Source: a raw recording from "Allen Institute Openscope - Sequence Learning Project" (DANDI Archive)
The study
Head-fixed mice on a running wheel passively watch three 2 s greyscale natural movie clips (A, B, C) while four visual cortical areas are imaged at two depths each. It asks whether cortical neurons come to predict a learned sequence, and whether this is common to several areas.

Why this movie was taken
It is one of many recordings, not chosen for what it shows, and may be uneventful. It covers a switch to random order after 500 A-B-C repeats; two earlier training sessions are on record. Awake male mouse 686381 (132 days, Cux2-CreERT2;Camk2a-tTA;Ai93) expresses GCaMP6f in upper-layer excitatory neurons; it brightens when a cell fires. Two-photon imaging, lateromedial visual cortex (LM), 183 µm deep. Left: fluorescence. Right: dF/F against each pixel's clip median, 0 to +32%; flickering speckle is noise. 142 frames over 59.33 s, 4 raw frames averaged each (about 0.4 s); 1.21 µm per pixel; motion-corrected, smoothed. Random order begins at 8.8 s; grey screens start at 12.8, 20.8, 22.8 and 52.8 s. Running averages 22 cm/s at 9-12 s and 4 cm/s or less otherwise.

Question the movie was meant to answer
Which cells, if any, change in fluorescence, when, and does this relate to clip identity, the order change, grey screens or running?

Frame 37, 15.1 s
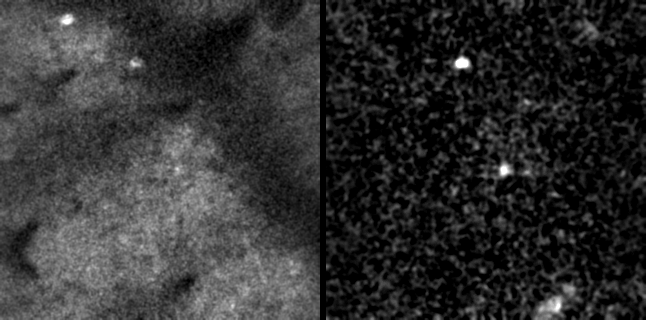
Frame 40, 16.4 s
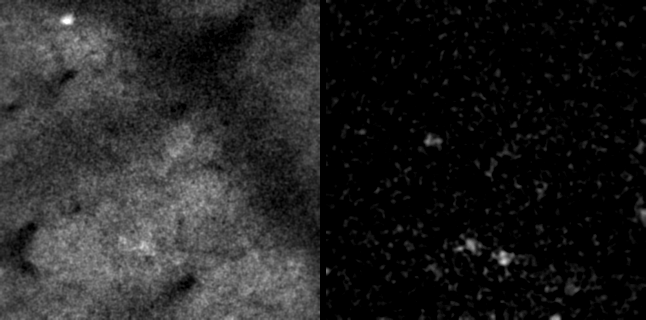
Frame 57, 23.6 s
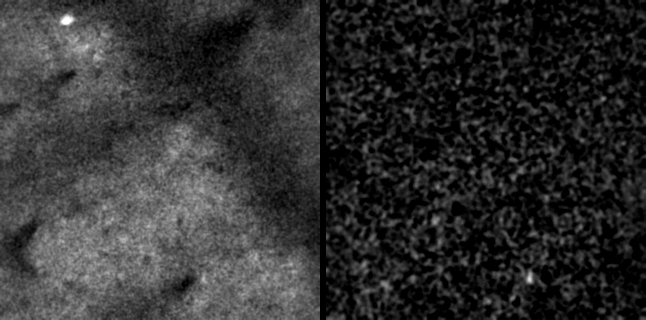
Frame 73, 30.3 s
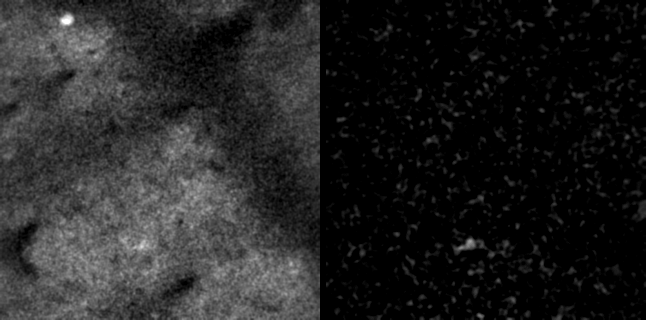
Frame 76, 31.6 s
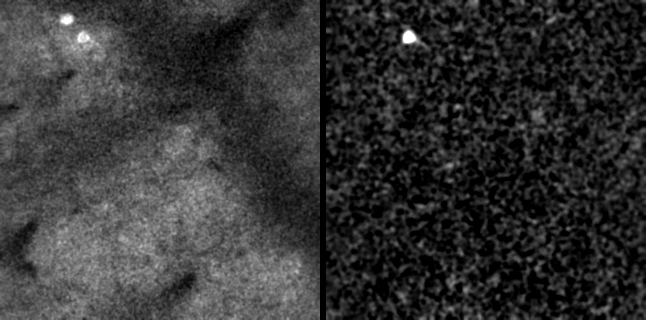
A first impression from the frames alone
Delayed grey response at about 1.1 s recruits a cluster of neighbouring somata after A but not after C. Seen: one ring-shaped soma fires at 13.9-14.3 s, and at 21.9 s three somata a few tens of micrometres apart fire together. At 13.5 s one of these places is only faintly raised, and at 53.9 s none of the three stands out. The first two greys followed A and the third followed C. Established: GCaMP6f is too fast for indicator delay to explain a lag of about 1 s. Inference: rebound from inhibition, memory of the preceding clip, or internal timing of an expected scene. In trained order B follows A, so activity while B is missing is worth asking about, but B itself did not clearly drive these cells. Their closeness suggests a local subnetwork.

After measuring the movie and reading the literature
One cell fires late after A turns grey
In one minute of recording from a mouse's visual cortex, one of 37 active neurons fired about a second after clip A gave way to a grey screen both times this happened and not clearly at any other time, but two neighbours joined strongly only once and only one grey followed clip C, so dependence on the earlier clip is untested.

The claim was that a group of neighbouring LM cells fires late when A gives way to grey, but not when C does. The deciding test, many greys after each clip with eye tracking, cannot be run: this excerpt holds two A-greys, one C-grey and no B-grey. The parts that can be tested mostly narrow the claim.

What is seen: three ring-shaped somata, 48-49 µm apart, beside a vessel shadow. One of the three, and one of 37 active cells, brightens by about 50% at 2 of 2 A-greys, and gives nothing comparable in the other 27 measured slots. The other two fire strongly at 1 of 2 A-greys. The delay is real but overstated: 1.1 s is the peak frame and firing starts at about 0.5-1.0 s. A soma elsewhere rises in the first grey frame at 3 of 3 movie-to-grey changes, so the indicator and frame timing do not cause the lag.

Against it: a delayed cell elsewhere in the field fires after C in this very movie, and in PM of the same mouse the C-grey recruited two late cells against 0, 1 and 1 for three A-greys. Pooled over this mouse's two movies, that is six cell-events in five A-greys and three in two C-greys. The chance of some cell repeating by accident is about 0.10 at the preset threshold; stricter versions give smaller values but were chosen afterwards. Both A-greys came with slight running, the C-grey in stillness, and the first A-grey followed a running-related dimming. The group event coincided with a local neuropil rise spreading tens of µm, absent at the first grey.

Other movies: delayed A-grey repeaters are 2 of 101 cells in V1 of another mouse, 0 of 21 and 0 of 65 in two PM movies.

Could processing produce it? Averaging four raw frames blurs onset by about 0.4 s but cannot create 50% rises in single somata; lateral shifts are at most 0.25 px. Excerpting one minute can: a contrast between two A-greys and one C-grey may be an accident of selection. A single imaging plane leaves small focus changes unmeasured.

Most likely (inference) cell 1 gives a slow, stimulus-specific response to the change from A's last frames to a blank, with a one-off local co-activation of neighbours. Expectation of B is unlikely: A followed by A or C also withholds B and is silent.

Nearest known is late, stimulus-selective V1 activity after brief gratings (PMC4537103); activity past stimulus offset after familiarisation (PMC8018737) and in grey after sequence training (PMC10849505) is also published. What is left is one LM cell seen twice. Averaging it over the 20 min of random order would settle it.

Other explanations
1. Arousal, running or eye movements (about 22%). FOR: both responsive greys fall in bins with slight running (4 cm/s; 2 and 1 cm/s), the C-grey in stillness; the first A-grey lies in a post-running dimming of the upper-left field (-3 to -4% in frames 32-35). Pupil and gaze are unavailable here, so untested. AGAINST: cells silent in the 22 cm/s bout and the 3 cm/s bin at 33-36 s, so running alone is insufficient; the second A-grey has no such dimming.
2. Chance or spontaneous local co-activation (about 20%; the best account of cells 2 and 3). FOR: one strong event each; local neuropil up only then; look-elsewhere p = 0.10. AGAINST: cell 1 repeats at z 24.
3. Missing-B expectation or internal timing (about 5%). FOR: A-to-B was trained; cell 3 has one z 4.0 frame in one A-to-B slot at 0.86 s. AGAINST: cells 1 and 2 have no B response at that lag; A-to-A and A-to-C, which also withhold B, give nothing; late cells also follow C. No untrained control.
4. Motion, focus or display artefact (about 3%). AGAINST: shifts at most 0.25 px; single somata brighten 40-50%. Focus shift along depth was not measured directly.

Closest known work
Nearest: PMC4537103 (opened). Flashed gratings in awake mouse V1 cause late L2/3 activity starting hundreds of ms later, lasting about 2 s and selective for the flash orientation, also by calcium imaging. Same: long delay, blank screen, selectivity for what came before. Differs: V1, brief flashes (no evident late LFP with flashes over 200 ms), no movie clips, not LM. What is left as new is only one LM cell at two A-greys.
PMC8018737 (opened): after familiarisation, 5-Hz V1 oscillations extend about 0.5-1 s past stimulus offset; rebound is suggested. Differs: patch clamp, gratings.
PMC10849505 (opened): L2/3 V1 omission activity after ABCD training and temporally specific activity in grey between sequences. Differs: omission made by holding the previous grating.
PMC10790627 (abstract only): familiarity-induced 4-8 Hz activity synchronised between V1 and LM.
PMC12094227 (abstract only): no discernible omission spiking in visual cortex, which weighs against the omission reading.

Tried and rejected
- Needed but impossible here: response probability by preceding clip (one C-grey, no B-grey); pupil and gaze; pre-training sessions.
- Reliable cluster: not supported, strong in 1 of 2 A-greys.
- Delayed grey firing follows A and not C: contradicted at population level in both movies with a C-grey.
- Lateral movement or splice: rejected.
- Running alone: rejected for these cells.
- B-scene timing: no B response in cells 1 and 2; one weak frame in cell 3.
- Matching cells to the earlier LM movie: local match 0.42, no active spot within 14 px, not testable.
- Look-elsewhere test: p = 0.10 at preset threshold, smaller only with criteria chosen afterwards.

